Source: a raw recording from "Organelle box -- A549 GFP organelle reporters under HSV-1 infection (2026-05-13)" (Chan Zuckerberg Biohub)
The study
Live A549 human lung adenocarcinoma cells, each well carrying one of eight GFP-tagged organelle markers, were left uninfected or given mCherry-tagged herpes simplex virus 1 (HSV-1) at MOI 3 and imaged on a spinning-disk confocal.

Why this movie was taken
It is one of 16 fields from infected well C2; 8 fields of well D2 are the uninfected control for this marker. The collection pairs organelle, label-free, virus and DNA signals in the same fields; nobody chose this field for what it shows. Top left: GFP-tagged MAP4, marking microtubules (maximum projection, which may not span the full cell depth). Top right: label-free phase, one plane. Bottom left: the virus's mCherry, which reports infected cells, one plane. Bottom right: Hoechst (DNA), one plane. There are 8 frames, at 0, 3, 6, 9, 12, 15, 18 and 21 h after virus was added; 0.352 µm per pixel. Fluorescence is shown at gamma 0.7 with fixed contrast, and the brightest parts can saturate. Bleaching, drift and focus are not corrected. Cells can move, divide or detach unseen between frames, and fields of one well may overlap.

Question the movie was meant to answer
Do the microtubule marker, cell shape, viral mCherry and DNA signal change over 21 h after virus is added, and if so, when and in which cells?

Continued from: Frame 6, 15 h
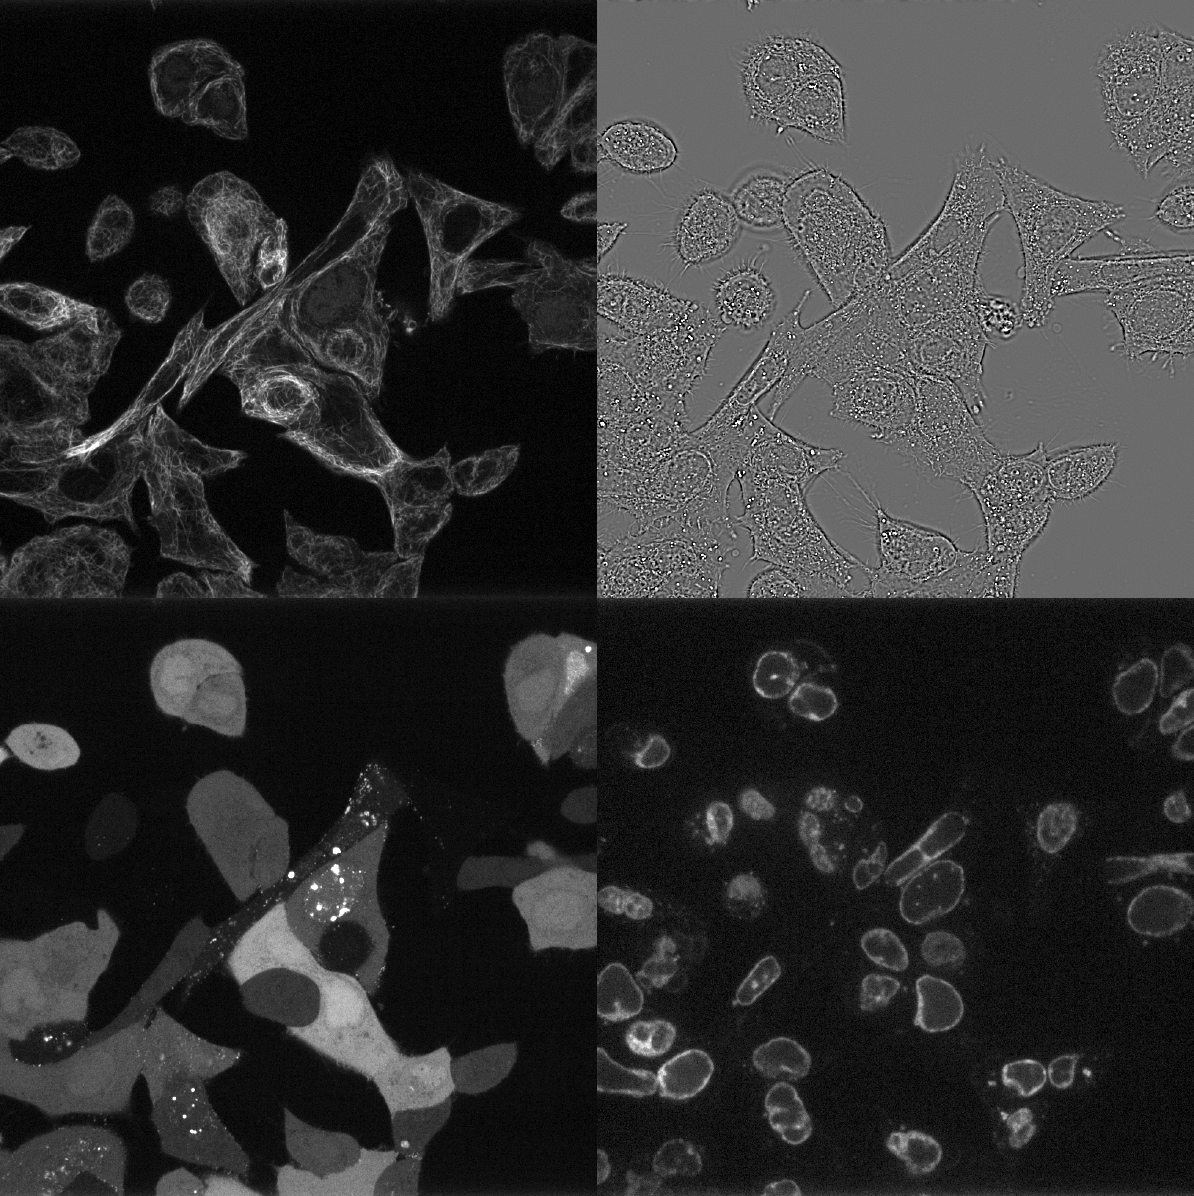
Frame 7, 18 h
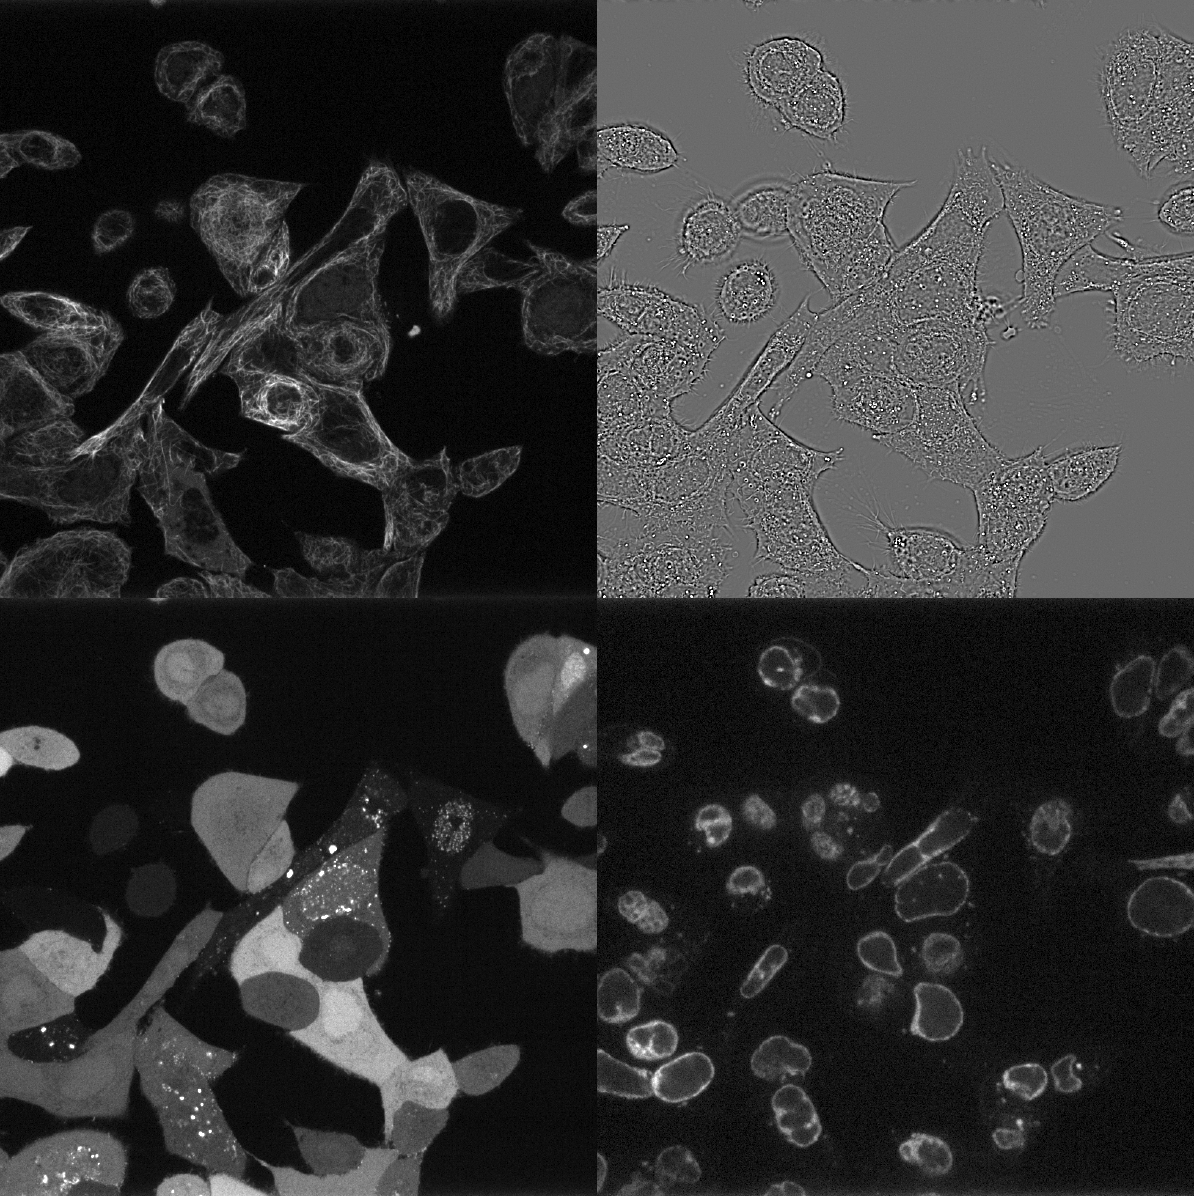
The infection is now recruiting late-reporting cells while neighbours keep separate viral protein pools. The triangular cell, dark or nearly so until now, has filled its nucleus with fine mCherry puncta around a signal-poor centre, and its chromatin looks coarser; this is probably early viral protein assembly, with little diffuse signal yet. The central oval cell has spread and become faintly positive, still without an obvious chromatin hollow. In its neighbour, a few large nuclear puncta have given way to many smaller ones, which now lie along the nuclear edge and in the surrounding cytoplasm as well as inside. Assemblies may be dispersing and leaving the nucleus: in other cells, new capsids gather near the nuclear envelope late in infection (PMC6832731). The tagged protein is unknown, though, and a focus shift could contribute.

The pair beside the long spindle and the left-margin pair now differ across sharp boundaries, with the formerly weaker cell in each now about one and a half to two times brighter. Their match at 15 h was thus a crossing of two separate time courses, not mixing. The upper pair has rounded into two cells divided by a cleft.

MAP4 filaments persist in most positive cells, but one punctate lower-left cell has turned hazy, possibly through partial microtubule loss or MAP4 release. The dying sphere has broken up.

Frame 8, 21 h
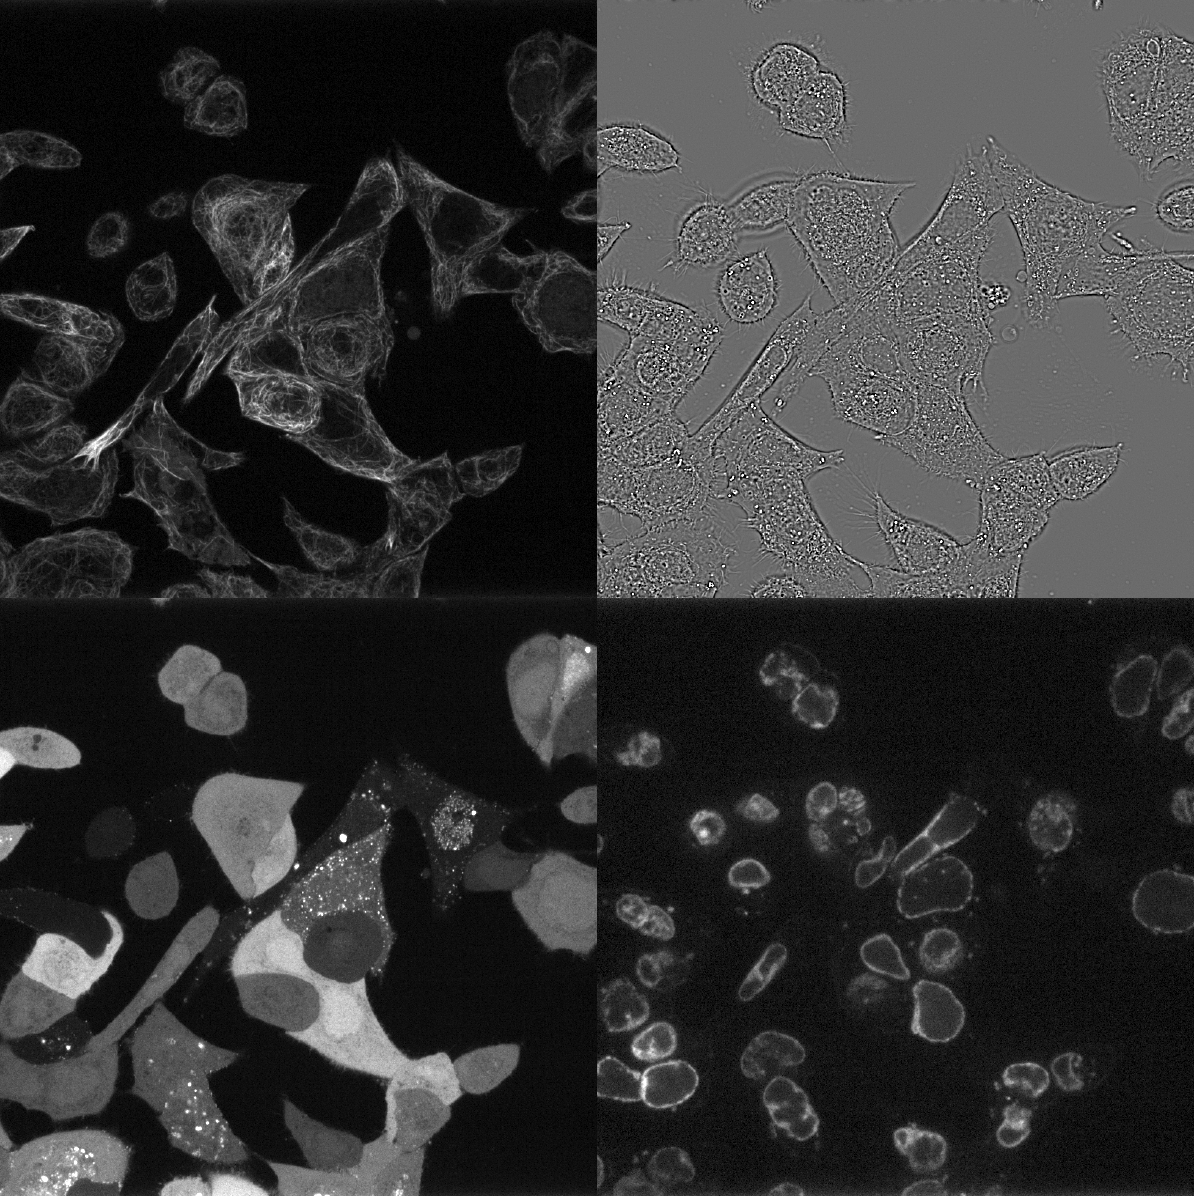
Infection is still advancing in late-reporting cells, while some already infected cells regain spread shapes and one heavily infected nucleus appears to fail. One of the two small rounded cells on the left has brightened in viral mCherry, its DNA now forms a cleaner rim around a hollow, and it has stretched into a teardrop. The central oval cell's chromatin is now gathering into a rim around pockets. In the upper pair, the rim of the brighter cell's nucleus has broken into clumps and its mCherry no longer marks out a nucleus, while its partner's stays sharp in the same plane. This is probably nuclear collapse, although the rounded cell may have tilted out of focus.

The positive lower cell that retracted by 15 h has regained the pointed process it had then and had lost by 18 h, so adhesion loss is partly reversible even during viral expression.

The triangular cell's nuclear mCherry has brightened further and its cytoplasmic signal has about doubled, with more puncta there, probably from continued viral protein accumulation, perhaps with some particle export; its chromatin remains textured. The left-margin pair has diverged further in mCherry, again arguing against fusion.

Filaments are clearer in the hazy lower-left cell, weakening the 18 h suggestion of lasting microtubule loss. MAP4-marked networks therefore outlast nuclear remodelling in most positive cells here. Some cells, including the bright-MAP4 arc at the left margin, remain nearly dark at 21 h, so reporting never became synchronous.

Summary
HSV-1 uses the host nucleus to express and copy its genome, and here it did so asynchronously. At 0 h the A549 cells form a cohesive island with dense MAP4-marked microtubules and textured chromatin. At 3 h cells remodel without detectable viral mCherry. By 6 h a few cells report, while the island has already opened into gaps and many dark cells have retracted or blebbed; uninfected fields instead fill in. At 9 h reporting spreads and Hoechst shows thin chromatin rims around hollows, probably because replication compartments displace host chromatin. By 12 h most of the island reports and rims are common. From 15 to 21 h mCherry rises further in many cells, neighbours overtake one another without mixing, and late cells join: the triangular cell gains nuclear puncta at 18 h. Microtubules reorganise into bundles, wavy arrays and rings around nuclei, but filaments persist in most positive cells, while two infected nuclei fill with MAP4-GFP haze at 15 h. One contracted cell fragments between 12 and 18 h, while others re-spread.

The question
Yes, all four signals change beyond the uninfected fields. Cell shape changes first, clearly by 6 h, largely in reporter-dark cells: three fields of the infected well lost cover between 3 and 6 h while three uninfected fields gained it and were nearly confluent by 21 h. Viral mCherry begins in a few cells at 6 h, reaches many at 9 h and most by 12 h. DNA hollowing is suggestive at 6 h, clear at 9 h and widespread by 12 h, mainly in positive cells; rim-dominated nuclei stay rare (0–8%) in uninfected fields. Microtubules rearrange with cell shape from 6 h, without general collapse. MAP4 brightness falls by about 40–50% over 21 h, against roughly 10–15% in uninfected fields, so bleaching alone cannot explain it, though thickness and focus may contribute. Hoechst dims by nearly half even without virus, so only its extra loss and its rearrangement bear on infection. Each condition is one well, and three-hour gaps blur the order of events within cells.

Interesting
First, viral mCherry takes two forms: some cells fill diffusely, others carry bright puncta. In one central cell large nuclear puncta give way by 18 h to small ones that also lie at the nuclear edge and in the cytoplasm, which would fit nuclear exit. In other work some fluorescent tags on a capsid protein cause nuclear aggregates (PMC3432071), so the tag could also shape them. Identifying the tagged protein, then staining for capsid and replication proteins, would test it.

Second, retraction precedes detectable reporting and is sometimes reversible; the contracted central bright-MAP4 cell re-spreads by 15 h. Its absence from uninfected fields points to the virus-treated well, through early viral effects or neighbour signals. Minute-scale imaging with replicate wells and UV-inactivated virus would help.

Third, filaments survive here although HSV-1 ICP0 dismantles microtubule networks in Vero cells (PMC2882321). Cell type or stabilisation by the tagged MAP4 could protect them; this is a guess. Tubulin staining of infected cells without the tag would decide, and would show whether the nuclear GFP haze is released MAP4.

